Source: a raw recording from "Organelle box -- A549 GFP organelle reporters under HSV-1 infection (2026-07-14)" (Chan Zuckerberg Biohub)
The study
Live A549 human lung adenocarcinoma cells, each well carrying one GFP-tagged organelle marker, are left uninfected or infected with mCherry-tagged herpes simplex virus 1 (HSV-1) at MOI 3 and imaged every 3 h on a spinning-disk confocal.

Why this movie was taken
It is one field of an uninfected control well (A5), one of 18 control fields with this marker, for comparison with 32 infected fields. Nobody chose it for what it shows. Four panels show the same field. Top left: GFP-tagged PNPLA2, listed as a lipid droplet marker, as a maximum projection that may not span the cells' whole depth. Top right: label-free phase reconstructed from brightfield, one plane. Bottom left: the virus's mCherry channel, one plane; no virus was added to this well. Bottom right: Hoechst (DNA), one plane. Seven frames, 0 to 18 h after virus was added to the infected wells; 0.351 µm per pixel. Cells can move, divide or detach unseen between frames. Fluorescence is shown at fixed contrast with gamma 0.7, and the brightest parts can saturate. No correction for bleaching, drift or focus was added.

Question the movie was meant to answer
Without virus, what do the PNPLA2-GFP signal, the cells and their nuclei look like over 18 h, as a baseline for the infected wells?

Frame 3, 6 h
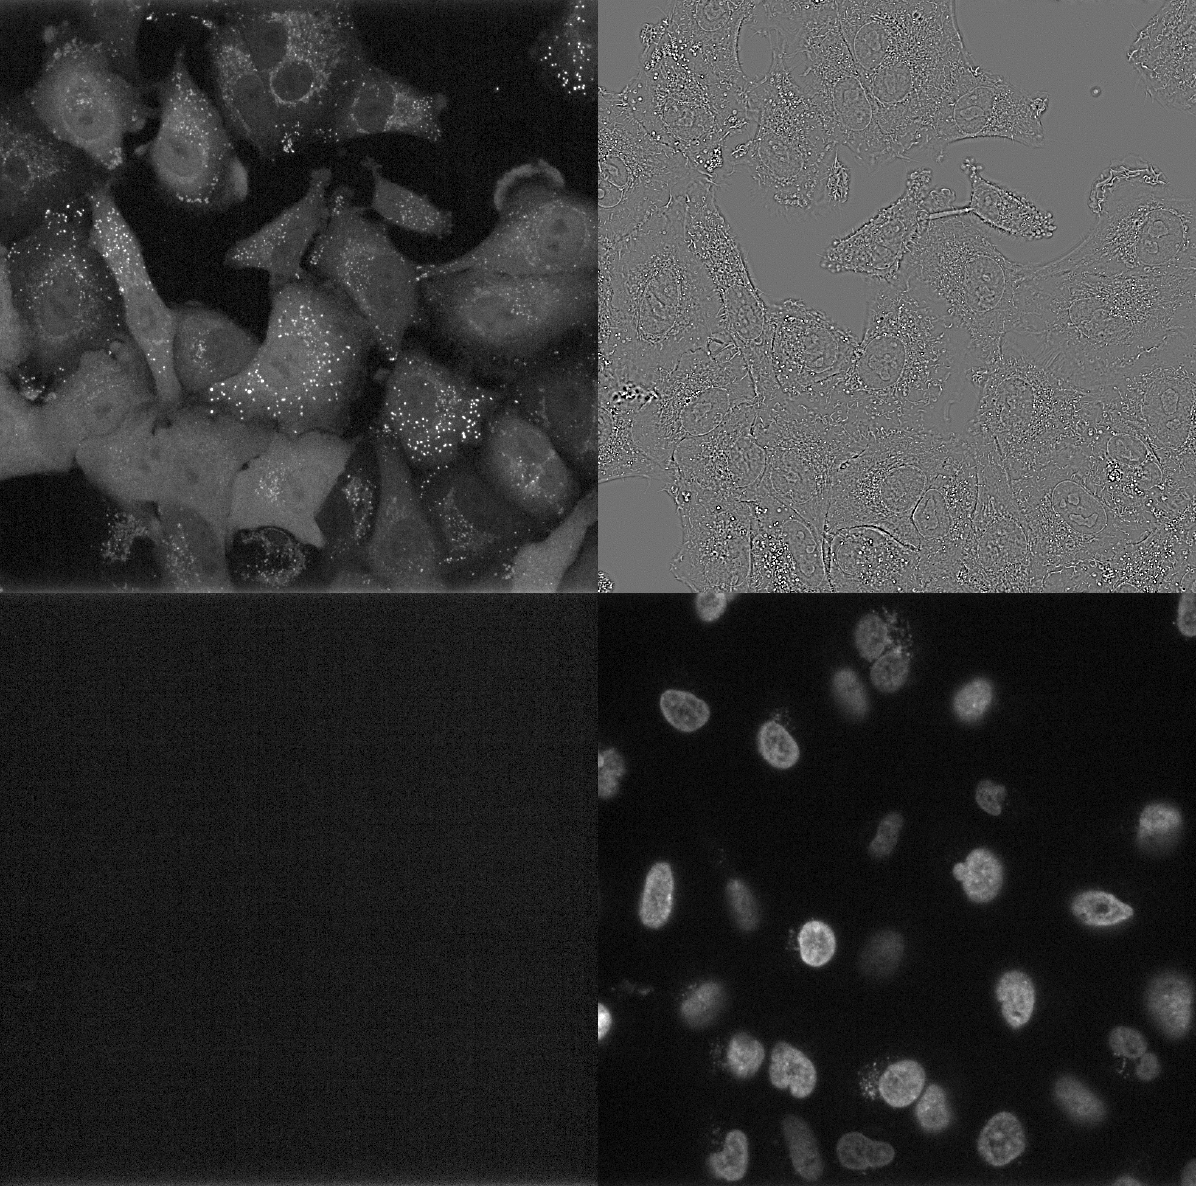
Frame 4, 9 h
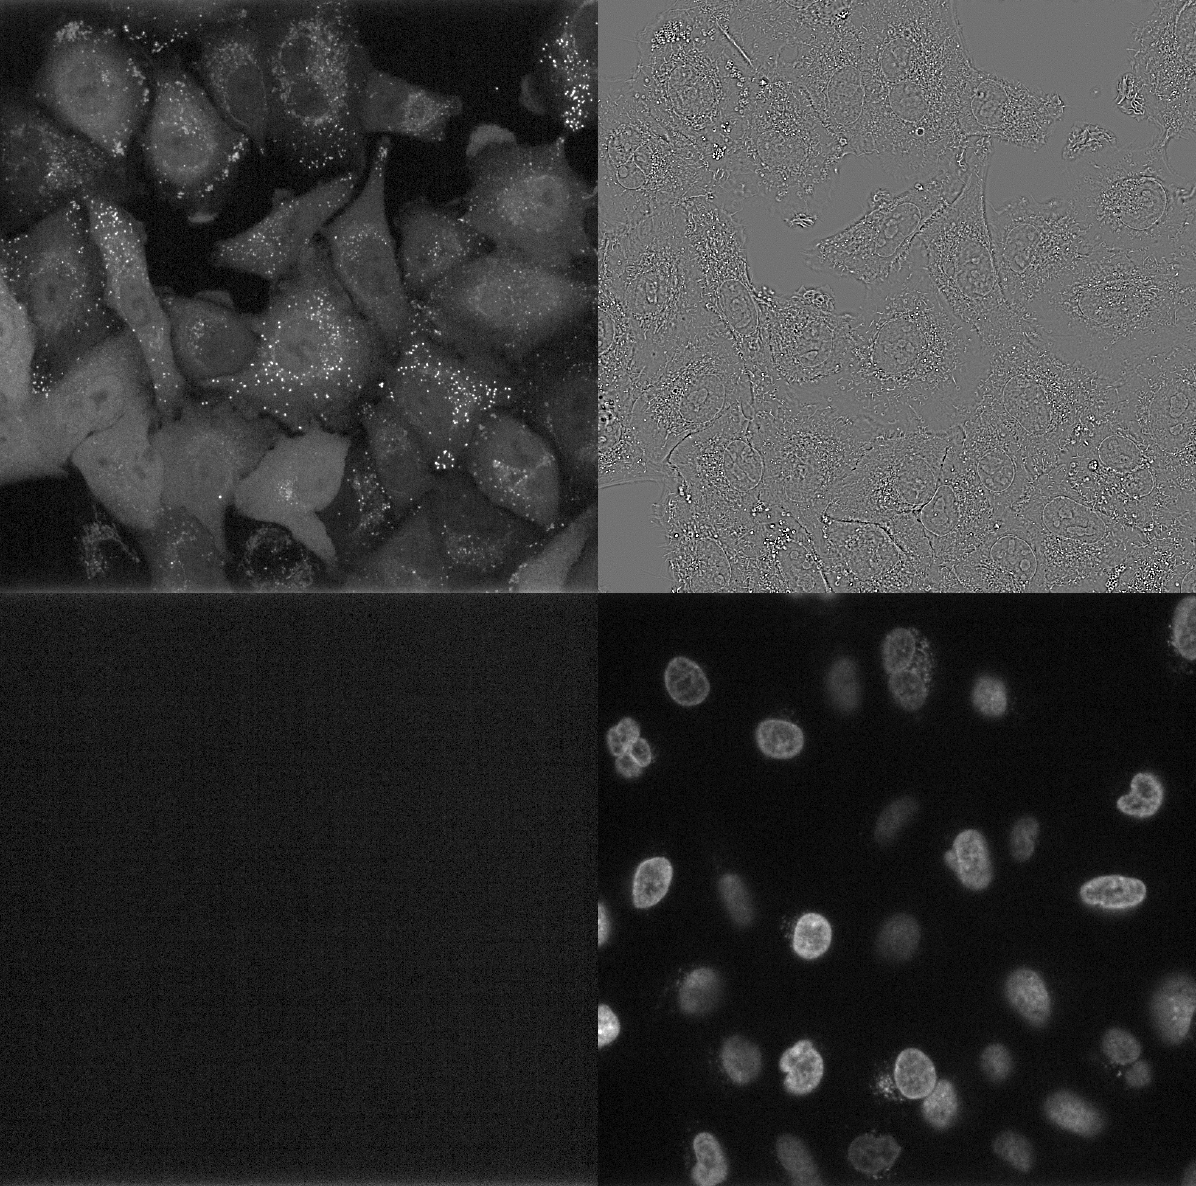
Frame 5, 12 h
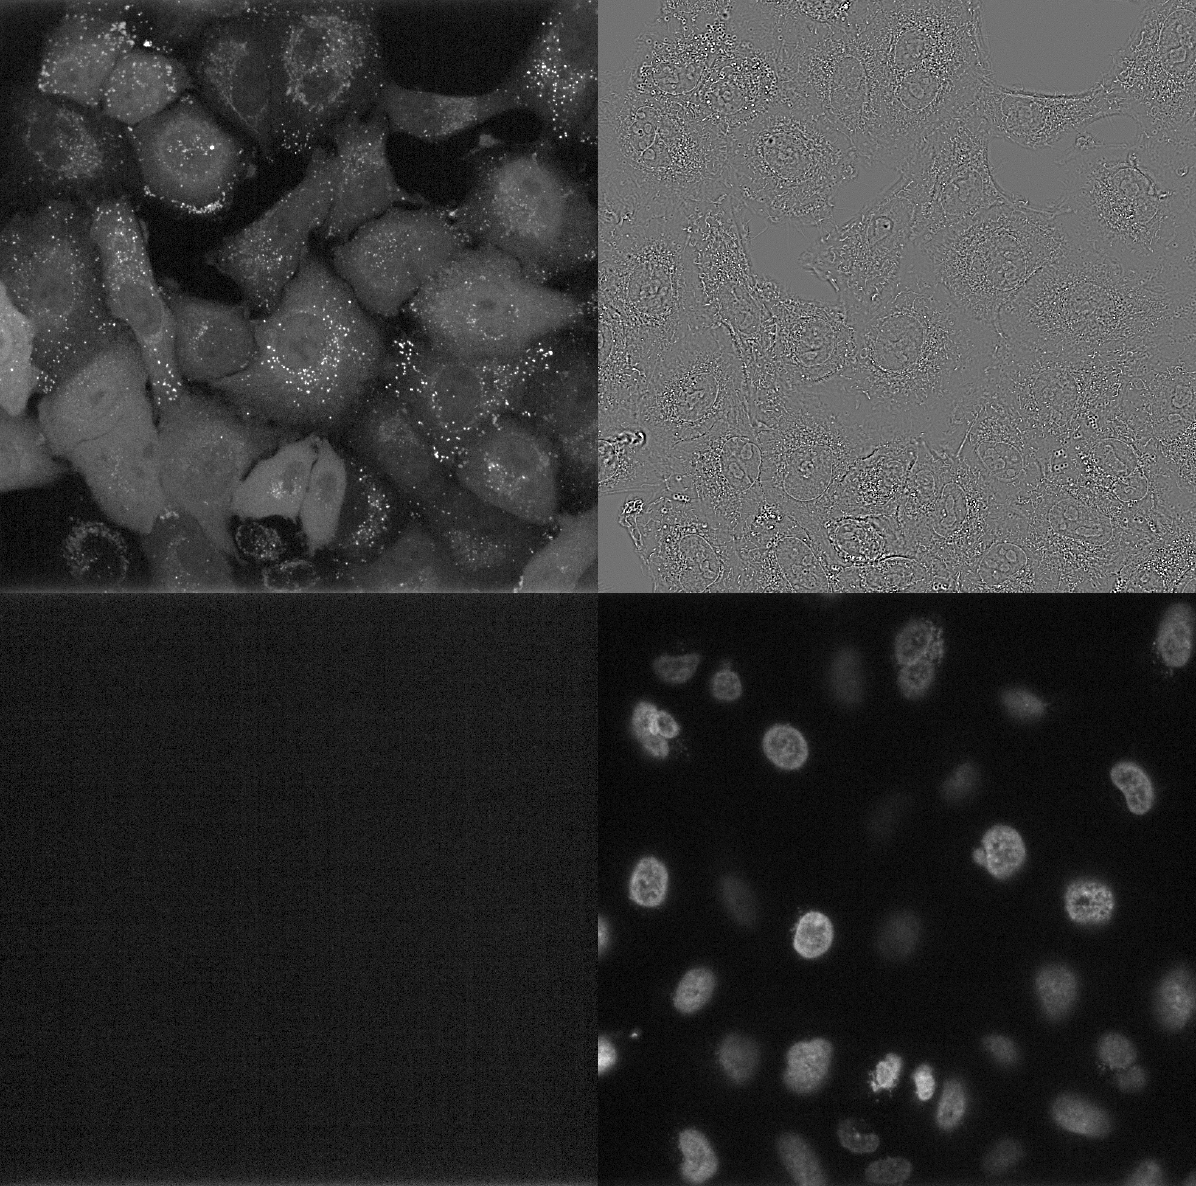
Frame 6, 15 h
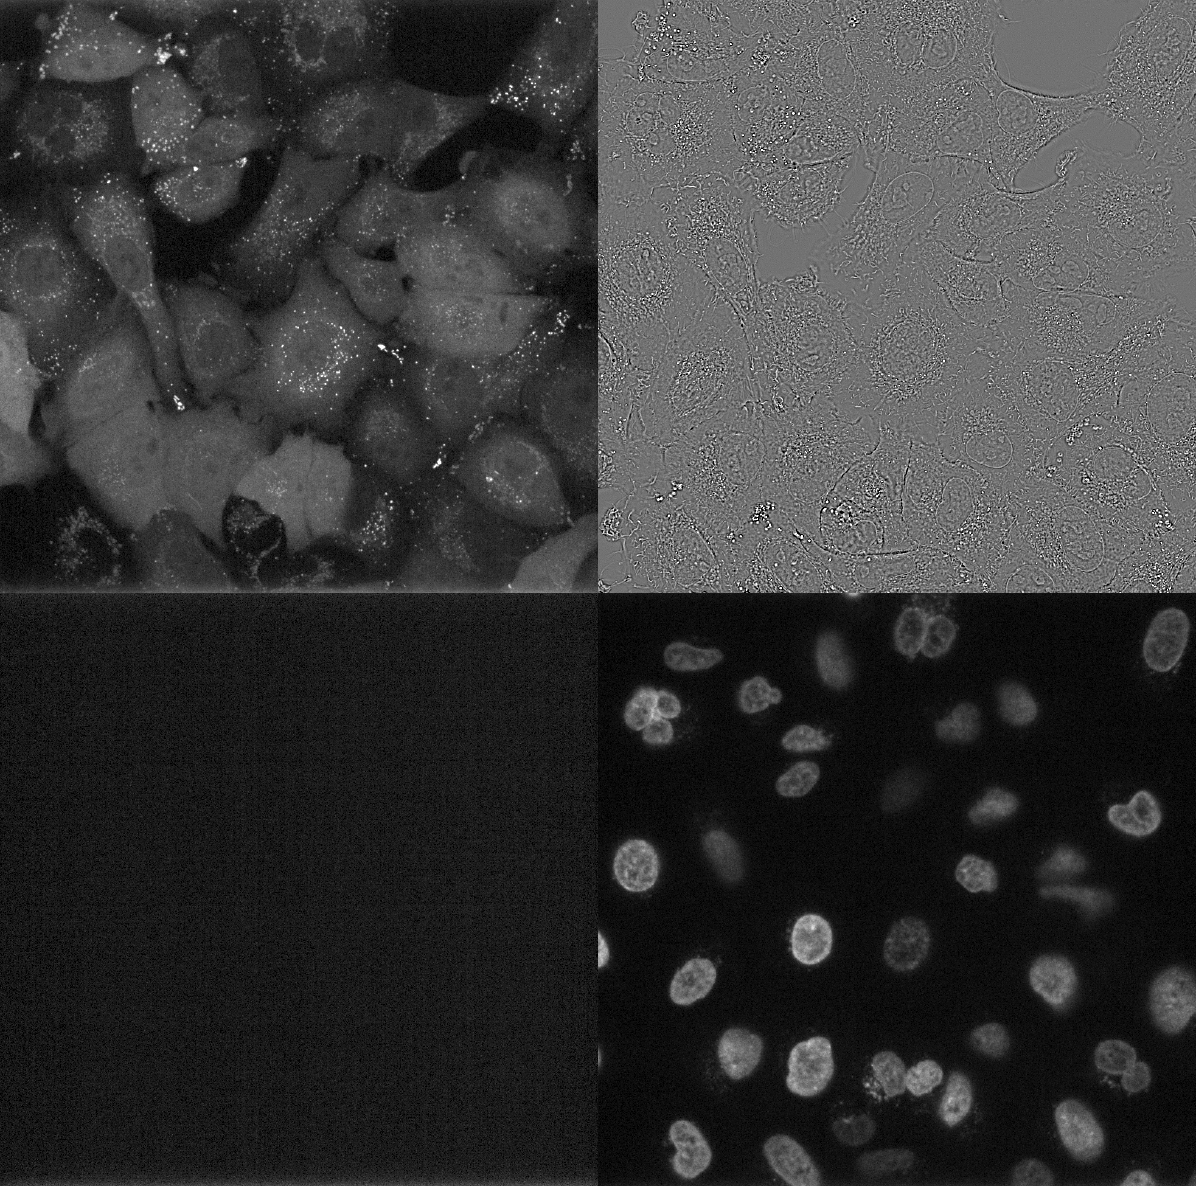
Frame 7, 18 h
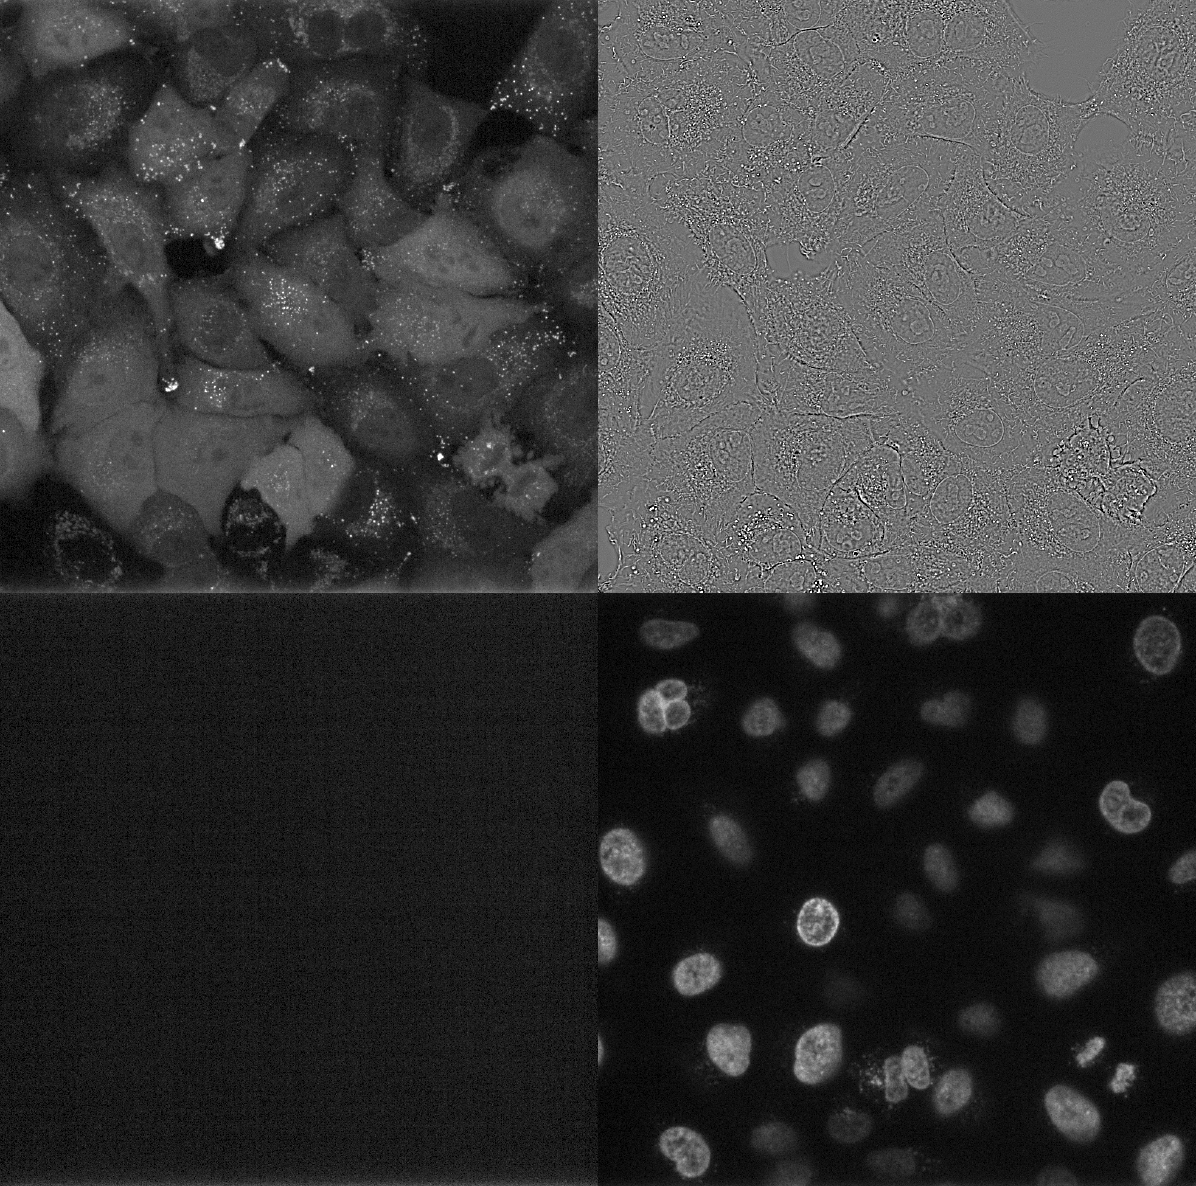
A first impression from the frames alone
A non-dividing cell moves its PNPLA2 puncta to its edge before losing them, while bright clumps appear at nearby cell borders. Seen: this cell holds many large puncta at 6-9 h, mostly at its periphery by 12 h, and few at 15 h although its nucleus remains in view. At 15 h, compact and very bright clumps sit at nearby cell borders. Inference: peripheral transport may precede lipolysis or release of droplet or lysosome material, or retracting edges may leave it behind. Known: peripheral dispersion of droplets can help lipase access and contact with mitochondria in other cells. Focus change and unlinked debris are the main alternatives.

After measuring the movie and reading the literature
Bright fat-droplet spots sit nearer cell edges
In one uninfected lung cancer cell, bright spots of a fat-droplet enzyme moved outward over hours and one group tightened into a clump that stayed put as the nucleus moved away; in four control fields the brightest spots also sat farther from nuclei by 6 hours, although limited imaging depth could explain part of that.

What would settle this cannot be run here: there are no raw stacks, membrane marker, droplet dye or inhibitor, and frames are 3 h apart.

The cell right of the central one keeps one nucleus in view from 3 to 18 h and does not divide. At 6 h its large PNPLA2-GFP puncta fill the body; by 12 h they lie in a right arm, an upper-left tail and a lower tip. The share more than 10 µm from the nucleus rose from 8% at 3 h to 28% at 12 h, though the median distance barely changed after 9 h. Signal left the body box and rose in the arm box. The outward move is there, in projection.

The loss is only partly confirmed. The right arm still holds many puncta at 15-18 h. The surrounding window fell 40% from 12 to 15 h while the field fell 23%. Lipolysis is untested.

The lower bright clump at 15 h did not first arrive then. A looser cluster lay there at 9 and 12 h, with similar signal, and tightened from about 4 to 2.5 µm radius of gyration while the nucleus moved some 16 µm. A retracting or left-behind tip is the simplest reading, for this one clump. It could still be attached or belong to a neighbour. The upper-left clump is less certain. Static clumps are uncommon: 58 of 332 clump-intervals persisted in place in four controls, 2 of 27 here.

In 4 of 4 control fields from two wells, the brightest tenth of puncta lie farther from nuclei than the dim half at 6 h (5.7-7.8 against 1.9-2.7 µm). Scaling to cell-covered area keeps this in 4 of 4, so spreading alone is unlikely. Matching local brightness keeps it in 12 of 16 field-times. But excluding the 3 µm round nuclei leaves 12 of 24 field-times, and 2 of 4 at 6 h. A projection that misses bright puncta above thick perinuclear cytoplasm could therefore produce much of it. The bias is absent at 0 h in the controls, when focus is softer, yet present at 0 h in an infected field, so I do not claim a general onset. In both infected fields it is gone by 12-15 h, when cells round.

The record has no paper. The nearest work opened shows melanoma cells packing droplets in extremities and leaving droplet-filled tips (PMC10799373); droplet dispersion during unloading and starvation is also known (PMC4446796). What remains is an ordinary-looking A549 example, plus an unproven preference of the brightest puncta for the periphery.

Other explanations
1. Projection depth or focus: about 35% as the main cause of the field pattern, 20% for this cell's shift. For: the projection may not span the cell; the effect halves once the nucleus and the 3 µm round it are excluded; nuclear-edge sharpness rises in all four controls after 0 h (e.g. 0.065 to 0.090 by 6 h, main). Against: it remains in 12 of 24 field-times outside that zone and after brightness matching in 12 of 16.
2. Cell spreading alone, about 15%. For: cells expand over 0-6 h. Against: bright puncta are more peripheral relative to the cell-covered area in 4 of 4 at 6 h, while dim ones match it.
3. Unrelated debris or a neighbour's material: about 25% for the lower clump, 40% for the upper-left one. For: clumps exist from 3 h, e.g. (364,397); cells touch here, and refractile bodies of the right neighbour lie close. Against, lower clump: a looser precursor of similar signal lay there at 9 and 12 h.
4. Lipolysis or bleaching for the loss, about 20% lipolysis. For: the loss exceeds the field's. Against: much signal is found in arms and clumps; no dye or inhibitor.
5. Lysosomes or endosomes rather than droplets, about 20%: not excluded; marker and phase favour droplets.
6. Release to a neighbour, about 5%: no evidence.

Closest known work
Nearest opened: PMC10799373 (passages; melanoma FEMX-I). Same: lipid droplets concentrate at cell extremities; tips that do not fully retract are left behind as 2-6 µm droplet-filled bodies, mainly at division, rarely behind migrating cells. Differs: identity shown by dyes and EM; not A549, not PNPLA2-GFP; the passages read give no compaction over hours.
PMC4446796 (passages opened). Same: droplets go from clusters round the nucleus to dispersed over hours, along detyrosinated microtubules. Differs: lipid-loaded then unloaded/starved cells; no brightness-selective shift or left-behind clump in the passages read.
PMC13539429 (abstract only): polarised droplets and ATGL in Drosophila border-cell migration.
PMC11473597, PMC10718147 (openings only): migrasomes on retraction fibres; no droplets mentioned there.
Left as new: only a PNPLA2-GFP example in uninfected A549 cells and, unproven, the bias being strongest for the brightest puncta.

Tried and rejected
Rejected: stage drift; total loss of the puncta; uniform bleaching as the cause of the radial bias (within-frame ranks); a lower clump that first arrived at 15 h. Withdrawn after a check: that static, left-behind clumps are common (58 of 332 persist) and that depth is a minor rival. Withdrawn after rereading a check: that the bias generally develops after 0 h, since an infected field shows it at 0 h. Undecided: phase at the clumps (81st-83rd percentile lower, 45th-72nd upper-left, one plane). A check failed on a code error and was rerun as a check.

